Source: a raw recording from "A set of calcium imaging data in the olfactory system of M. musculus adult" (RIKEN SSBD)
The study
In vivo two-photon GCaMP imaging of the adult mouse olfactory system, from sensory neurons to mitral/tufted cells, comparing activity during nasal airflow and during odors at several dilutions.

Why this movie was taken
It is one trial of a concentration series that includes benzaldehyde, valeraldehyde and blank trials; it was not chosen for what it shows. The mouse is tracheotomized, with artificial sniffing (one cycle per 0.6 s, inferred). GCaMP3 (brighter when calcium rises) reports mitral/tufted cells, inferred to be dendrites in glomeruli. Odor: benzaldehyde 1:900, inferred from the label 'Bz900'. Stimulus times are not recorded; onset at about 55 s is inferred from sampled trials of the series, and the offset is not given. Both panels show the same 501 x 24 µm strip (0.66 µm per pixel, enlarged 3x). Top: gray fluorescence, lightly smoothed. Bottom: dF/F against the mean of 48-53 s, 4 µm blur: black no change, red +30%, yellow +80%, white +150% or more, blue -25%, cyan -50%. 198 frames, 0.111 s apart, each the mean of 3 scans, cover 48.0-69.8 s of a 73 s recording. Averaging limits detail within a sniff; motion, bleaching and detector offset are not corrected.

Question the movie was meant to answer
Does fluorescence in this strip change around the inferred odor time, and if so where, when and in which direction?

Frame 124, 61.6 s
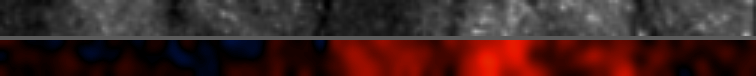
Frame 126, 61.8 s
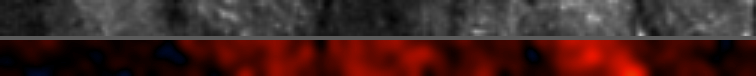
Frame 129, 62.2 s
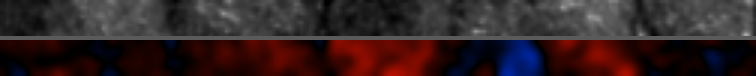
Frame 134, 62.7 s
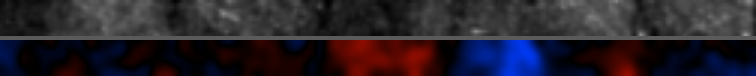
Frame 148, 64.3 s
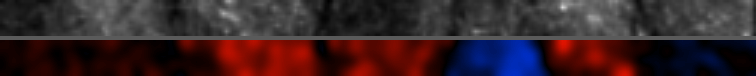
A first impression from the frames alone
The glomerulus excited longest goes below baseline for about 4 s and loses its sniff pulses. Seen: after a roughly 6 s plateau, the inner glomerulus collapses by 61.8 s. It then lies about 8-22% below its pre-odor mean until about 66 s, with no clear sniff peaks between about 62.3 and 64 s. Its borders stay sharp, and the near patch and gap stay at or above rest. Known: mitral/tufted suppression can come from reduced glutamate release or from inhibition. Inference: a loss of both tonic level and sniff pulses looks more like a gate on airflow-driven input (adapted sensory axons, or GABA-B/dopamine inhibition of them) than a simple subtraction. If so, strong odor would leave a local after-image in which the airflow signal is erased. Intrinsic potassium currents remain possible.

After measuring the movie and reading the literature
Strong odor briefly silences a glomerulus's breathing rhythm
In one mouse, after three of four odor trials, a single odor-processing unit of the olfactory bulb went dim and lost its breath-by-breath calcium pulses for about 4 seconds or longer, while at least one neighbouring unit kept pulsing.

What is missing comes first: no sensory-axon or glutamate signal, no flow record, no repeats. Cause is therefore inferred.

The observation holds. After about 6 s of excitation by benzaldehyde 1:900, the inner glomerulus falls to -10% (left) and -22% (right part) at 62.2-64 s and is back by 66-68 s. Its sniff pulses shrink to 0.28 and 0.16 of normal; 129 overlapping no-odor windows never went below 0.70 and 0.78. Leaving frequency free, or using plain variability, gives the same answer, and all ten sub-bands lose pulses. Averaging three scans keeps 94% of a signal at sniff frequency, so it cannot have produced the loss. Image shift is about 0.05 native pixel.

It occurs in 3 of 4 odor trials: both benzaldehyde doses and valeraldehyde 1:100. Valeraldehyde 1:300 keeps its pulses, as does the blank. All this is one glomerulus in one mouse. Of 17 region-trials with clear pulses beforehand, 7 lost more than half; 6 are the two halves of this glomerulus, and the other is patch B after benzaldehyde 1:100.

Breathing did not stop: gap pulses are 1.6-2.3 times normal in three odor trials. After benzaldehyde 1:100 the gap halves, and only the far patch, weak beforehand, shows continuing airflow.

The first reader inferred a gate. Level and pulse loss do match across pixels (r 0.91-0.96), and the drop is 1.2-1.6 times the lost pulse amplitude, near what missing pulses alone would remove from a baseline that contains them. But the ratio ranges from 0.64 to 1.76 by region, the far patch dips with pulses kept, and in the main movie level overshoots while pulses remain at 0.37-0.65. Lost drive is the best account; added suppression is not excluded.

On mechanism, benzaldehyde 1:100 has a lower late plateau yet an aftermath outlasting the excerpt, favouring an input-side cause such as sensory adaptation over calcium-driven currents. That is one pair of trials, and 1:100 has the higher early peak. Valeraldehyde 1:300, the weakest excitation, kept its pulses, which fits activity-dependent causes too. I put sensory adaptation at 40%.

The likely source paper could not be read. Post-odor suppression of mitral/tufted glomeruli is already reported (PMC13066794), suppressed output accompanies reduced glutamate (PMC8059884), and prolonged odor reduces peripheral input (PMC4585128). What I did not find in print is loss of the odor-free breathing pulses during that aftermath: a modest new case of a known kind.

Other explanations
1. GABA-B/D2 presynaptic inhibition of the same axons: not separable here; >8 s after Bz100 is long for it (established knowledge, untested). About 17%.
2. Lateral, granule-cell or other inhibition of M/T cells: gap and patch B are active during the Bz900 dip and could drive it; the drop slightly exceeds what lost pulses predict in Bz900. Against: strip neighbours are mostly quiet in the long Bz100 dip. About 18%.
3. Intrinsic M/T currents (Ca-activated K): over 17 region-trials, pulse loss is unrelated to late plateau (rho -0.05; not independent), and patch B after Val100 stays raised with pulses kept. But within the inner glomerulus, weak excitation (Val300) kept pulses and the early Bz100 peak is highest, as this rival predicts. About 15%.
4. Residual odor acting as receptor antagonist or inverse agonist: clearance not recorded. About 7%.
5. Focus drift, motion, bleaching, saturation: reverses in Bz900, absent in blank, shift <=0.05 native px there (0.27 in Bz100 inner, where structure correlation is only 0.60). <3%.
6. Artificial airflow changed at offset: Bz900, Val100 and Val300 gap pulses are 1.6-2.3x. In Bz100 the gap halves (0.51) and B falls to 0.38, so the evidence there rests on the far patch alone (10x, weak beforehand). <5%.

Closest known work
Nearest: PMC13066794 (opened): two-photon imaging of mouse M/T dendrites; ON and OFF glomerular responses are anticorrelated, an inverted odor afterimage including post-offset suppression; mechanism left open. Same: suppressed aftermath in M/T glomeruli. Left as possibly new: joint loss of odor-free sniff pulses, seen here in one glomerulus; in the passages I read no breath-locked amplitude was reported and dose scaling was named as open.
PMC8059884 (opened in passages): suppressive M/T calcium nearly always accompanies reduced glutamate; suggests OSN adaptation, receptor inhibition or less ongoing drive. Its suppression window ends 0.5 s past odor.
PMC4585128 (abstract and passages): 30 s odor habituates glomerular responses; attributed to reduced peripheral input. Tests later odor responses, not airflow pulses.
PMC7378796 (passages): sniff-locking in OSNs and M/T without odor; no post-odor loss in passages read.
PMC3610170 (passages): sniff-triggered M/T model with habituation.
PMC5719977 (passage a check, abstract): mitral cells adapt to continuous odor; no offset passage matched.
PMC6397952 (abstract a check, passages): concentration steps; no matching result found.
Patterson et al. 2013 PNAS (odor afterimage): only seen cited, not opened.

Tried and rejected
Rejected: blank or time effect (blank inR level +3%, pulses 1.15). Rejected: noise (129 overlapping no-odor windows). Rejected: changed sniff frequency or fixed-frequency fitting (free-frequency and SD measures agree). Rejected: 3-scan averaging hiding pulses (a 0.111 s mean keeps 94% of a 1.668 Hz signal, and applies equally before odor); it could hide only faster structure. Excerpt: starts at 48 s and ends at 69.8 s, so Bz100 recovery is unseen. Strip view: one 24 µm band, so neighbours outside are unseen. Rejected: focus or motion in the main movie. Rejected: every strongly excited glomerulus dips (outer glomerulus and Val100 patch B stay above rest). Withdrawn from my first draft: a general dose rule; duration was longer at 1:100 than 1:900 in a single benzaldehyde pair. Not supported: single-gain recovery. Exponential offset fits were unusable for Val300 and for outer traces. The rho of 0.91 between level and pulse ratio mixes excited and silenced, non-independent regions, so I do not lean on it. Trial brightness differs (blank about twice as bright), so only within-trial ratios were compared.

